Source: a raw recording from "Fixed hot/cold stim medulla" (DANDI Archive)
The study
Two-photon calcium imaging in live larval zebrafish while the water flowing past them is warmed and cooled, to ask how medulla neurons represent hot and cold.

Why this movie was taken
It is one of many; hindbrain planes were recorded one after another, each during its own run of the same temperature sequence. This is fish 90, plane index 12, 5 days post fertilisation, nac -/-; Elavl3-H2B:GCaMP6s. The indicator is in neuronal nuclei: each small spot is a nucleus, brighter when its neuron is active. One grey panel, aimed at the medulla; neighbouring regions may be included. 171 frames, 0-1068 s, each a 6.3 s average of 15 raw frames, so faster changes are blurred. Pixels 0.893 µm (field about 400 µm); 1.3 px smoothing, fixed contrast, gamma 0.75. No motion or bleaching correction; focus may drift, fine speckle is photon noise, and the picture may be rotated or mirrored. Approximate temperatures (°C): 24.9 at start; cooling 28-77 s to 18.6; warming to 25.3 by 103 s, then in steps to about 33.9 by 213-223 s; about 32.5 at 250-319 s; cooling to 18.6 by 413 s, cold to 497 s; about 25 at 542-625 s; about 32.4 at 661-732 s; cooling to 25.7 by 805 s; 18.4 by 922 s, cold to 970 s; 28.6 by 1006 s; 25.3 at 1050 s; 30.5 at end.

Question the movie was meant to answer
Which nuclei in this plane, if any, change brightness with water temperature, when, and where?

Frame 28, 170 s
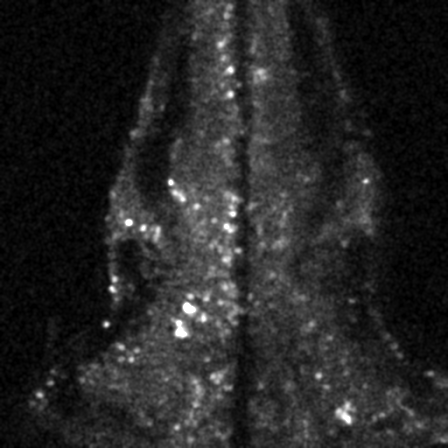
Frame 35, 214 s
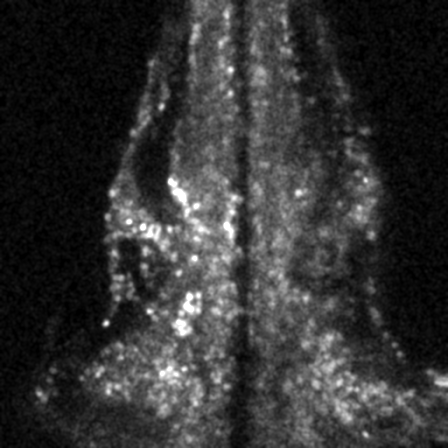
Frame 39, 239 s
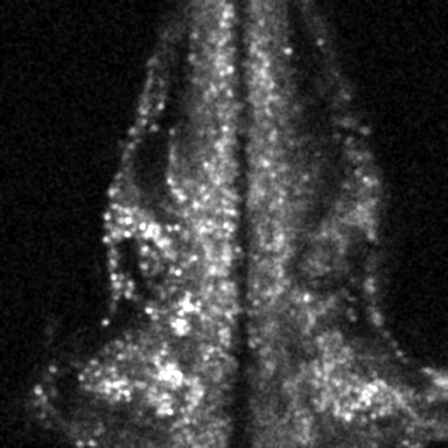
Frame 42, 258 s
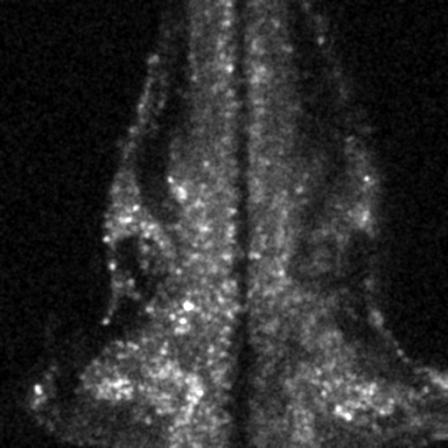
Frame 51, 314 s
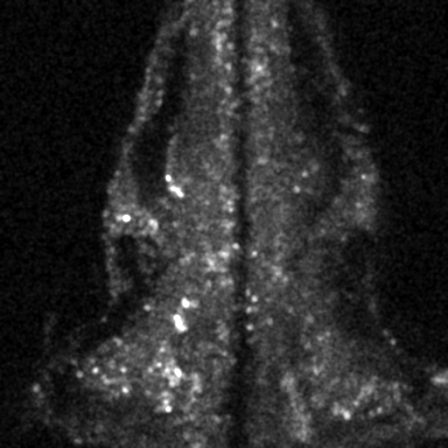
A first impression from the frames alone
One-sided pair of neuron groups bright in warmth, with tonic landmark cells in focus in both warm and cool views. Seen: both groups are intense at 170-182 s, 214-239 s and 660-729 s, and again at 1024-1030 s (earlier note). They fade as the water cools. At 182 s (near 29 °C) the midline cluster and the bright nucleus of each lateral territory are in focus together with the groups. At 0 s (24.9 °C), 427 s (cold) and 823 s (about 25 °C) the same landmark cells are in focus and the groups are dark. Depth loss alone explains this poorly. No equally bright mirror-image pair appears at any time. They also change at constant temperature, weak at 302 s and intense at 314 s, so temperature is not their only input. Inference: a small lateralised warm-responsive or heat-premotor group, or a bilateral group whose partner lies outside a tilted plane.

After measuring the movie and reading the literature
Warm-active neuron groups have right-side partners
Two small clusters of hindbrain neurons in one young zebrafish light up when the water is warmer than about 28 °C, and matching clusters on the other side appear in a few frames, so the response is probably two-sided although only one side is seen for most of the recording.

The test this finding most needs, a depth stack or a second fish at the same depth, cannot be run with the material available. What follows concerns one fish.

Two tight clusters of nuclei on the left of the deep hindbrain, about 23 µm apart, light up above about 28 °C. Because focus drifts with temperature, I compared frames with similar tissue structure away from the clusters. They are dark in 38 of 38 frames below 26 °C and brighter than every one of those in 48 of 48 frames above 28.3 °C. That match was uneven, so I narrowed it: 13 cool frames reach at most 0.06, 12 warm frames have a median of 0.42 and a minimum of 0.11. A template built from cool frames alone gives the same separation. While cooling, at frames 127 to 128, the clusters drop from 0.40 to 0.07 with no unusual change in structure. The neighbouring plane 13, a separate run, shows them again. Warm activity is well supported; a shift of a few micrometres is not excluded.

The claim that no equal mirror pair ever appears is wrong, but narrowly. In frame 27 a right-hand pair reaches display white while the left is still dim. A weaker one appears in frame 105, and another in frames 167-168 with the left dark. Pair scores there lie in the top 0.4% of right-side positions for frames 27, 105 and 170, and 2% for frame 167, although template matches are modest. Only 2 of 59 warm frames pass 0.3 on the right, against 42 on the left.

Why the right is so rarely seen is unresolved. In favour of a tilted, drifting plane, the right pair vanishes at the two largest pattern steps in the movie, where the otic hole and skin also jump. Against it, right brightness does not follow my focus index (rho 0.14), and in frames 164-168 the sides swap while the index hardly moves. A real difference in timing between the sides therefore remains possible, at about one in four.

Each frame averages 15 raw frames over 6.3 s. That could mix two focal positions within frames 27 or 105 and blur fast alternation between sides; it cannot create the sustained left signal. The single plane itself could create the one-sided look, and clipping hides true peak sizes.

What the clusters encode is untested: they flicker at constant 32.5 °C and rise once during cooling, so movement may contribute. The nearest paper I opened, on z-motion artefacts (PMC7318612), supplies the caution. What is left is one more warm-active hindbrain group, probably paired, in one fish.

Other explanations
1) Real left-right difference in duration or timing, or alternation of sides. FOR: 42 against 2 of 59 warm frames above 0.3; left then right in frames 164-168 at nearly constant index; plane 13 left-only. AGAINST: right pair lost at a focus jump in frames 27->28 and 105->106. About 0.25.
2) Pure focus artefact. FOR: left follows the index in warmth (rho 0.68); the match narrows the effect from 0.57 to about 0.4. AGAINST: no overlap of warm and cool frames in narrow bins or with a cool-only template. A shift of a few micrometres below the index's resolution is not excluded. About 0.08.
3) Motor or arousal activity more common in heat. FOR: plateau flicker unrelated to the index; rise to 0.21 at frame 10 while cooling. AGAINST: nothing decisive, no tail record. About 0.5 that it contributes; compatible with the main reading.
4) Chance bright nuclei at the mirror site. FOR: modest NCC, null maxima near or above several values, 12 px offset. AGAINST: top 0.4% pair score at frames 27, 105 and 170. About 0.15.
5) Noise, display scaling or averaging for the left groups. Excluded: fixed contrast, over 40 SD above cold, three warm epochs, second plane.

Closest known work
Nearest opened: PMC7318612 (passages), z-motion correction in two-photon imaging of mouse synapses. Same: cells change brightness by going in and out of focus, so activity needs an activity-independent depth marker. Differs: mouse synapses and locomotion; it states that somata usually change little over a few micrometres. Left as new here: only a case of warm-active paired groups in one zebrafish plane.
PMC13121368 (passages): CaMPARI2 activity mapping in larval zebrafish. Same: stimulus-evoked hindbrain maps. Differs: passages read concern acoustic stimuli.
Not opened, abstract openings only: PMC10545542 (bilateral reticulospinal neurons, electrical stimulation), PMC4841782 (ARTR, side-biased hindbrain turning region, no temperature stimulus), PMC8456632 (temperature alters larval exploration).
Recalled, not found or tested: earlier whole-brain heat imaging in larval zebrafish describing heat-responsive hindbrain neurons. 'Known kind' rests on this and on the dataset's own aim.

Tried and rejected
Raw correlation with temperature (0.76) was rejected as proof because focus follows the temperature programme. My first focus match (index >0.05) was found unbalanced and partly circular, so it was narrowed and repeated with a cool-only template. Matching plane 13 frames to plane 12 gave no absolute depth. Mirrored-template NCC was too weak alone (null maxima 0.52-0.62); an unmirrored control gave 0.39 in frame 27 and up to 0.55 elsewhere. A strict reflection of the left coordinates gave only 0.2 at frame 27, because the upper right group is offset; the free-position value is 0.54. The index did not explain plateau flicker. Naming the groups (reticulospinal or trigeminal motor) was left as speculation.

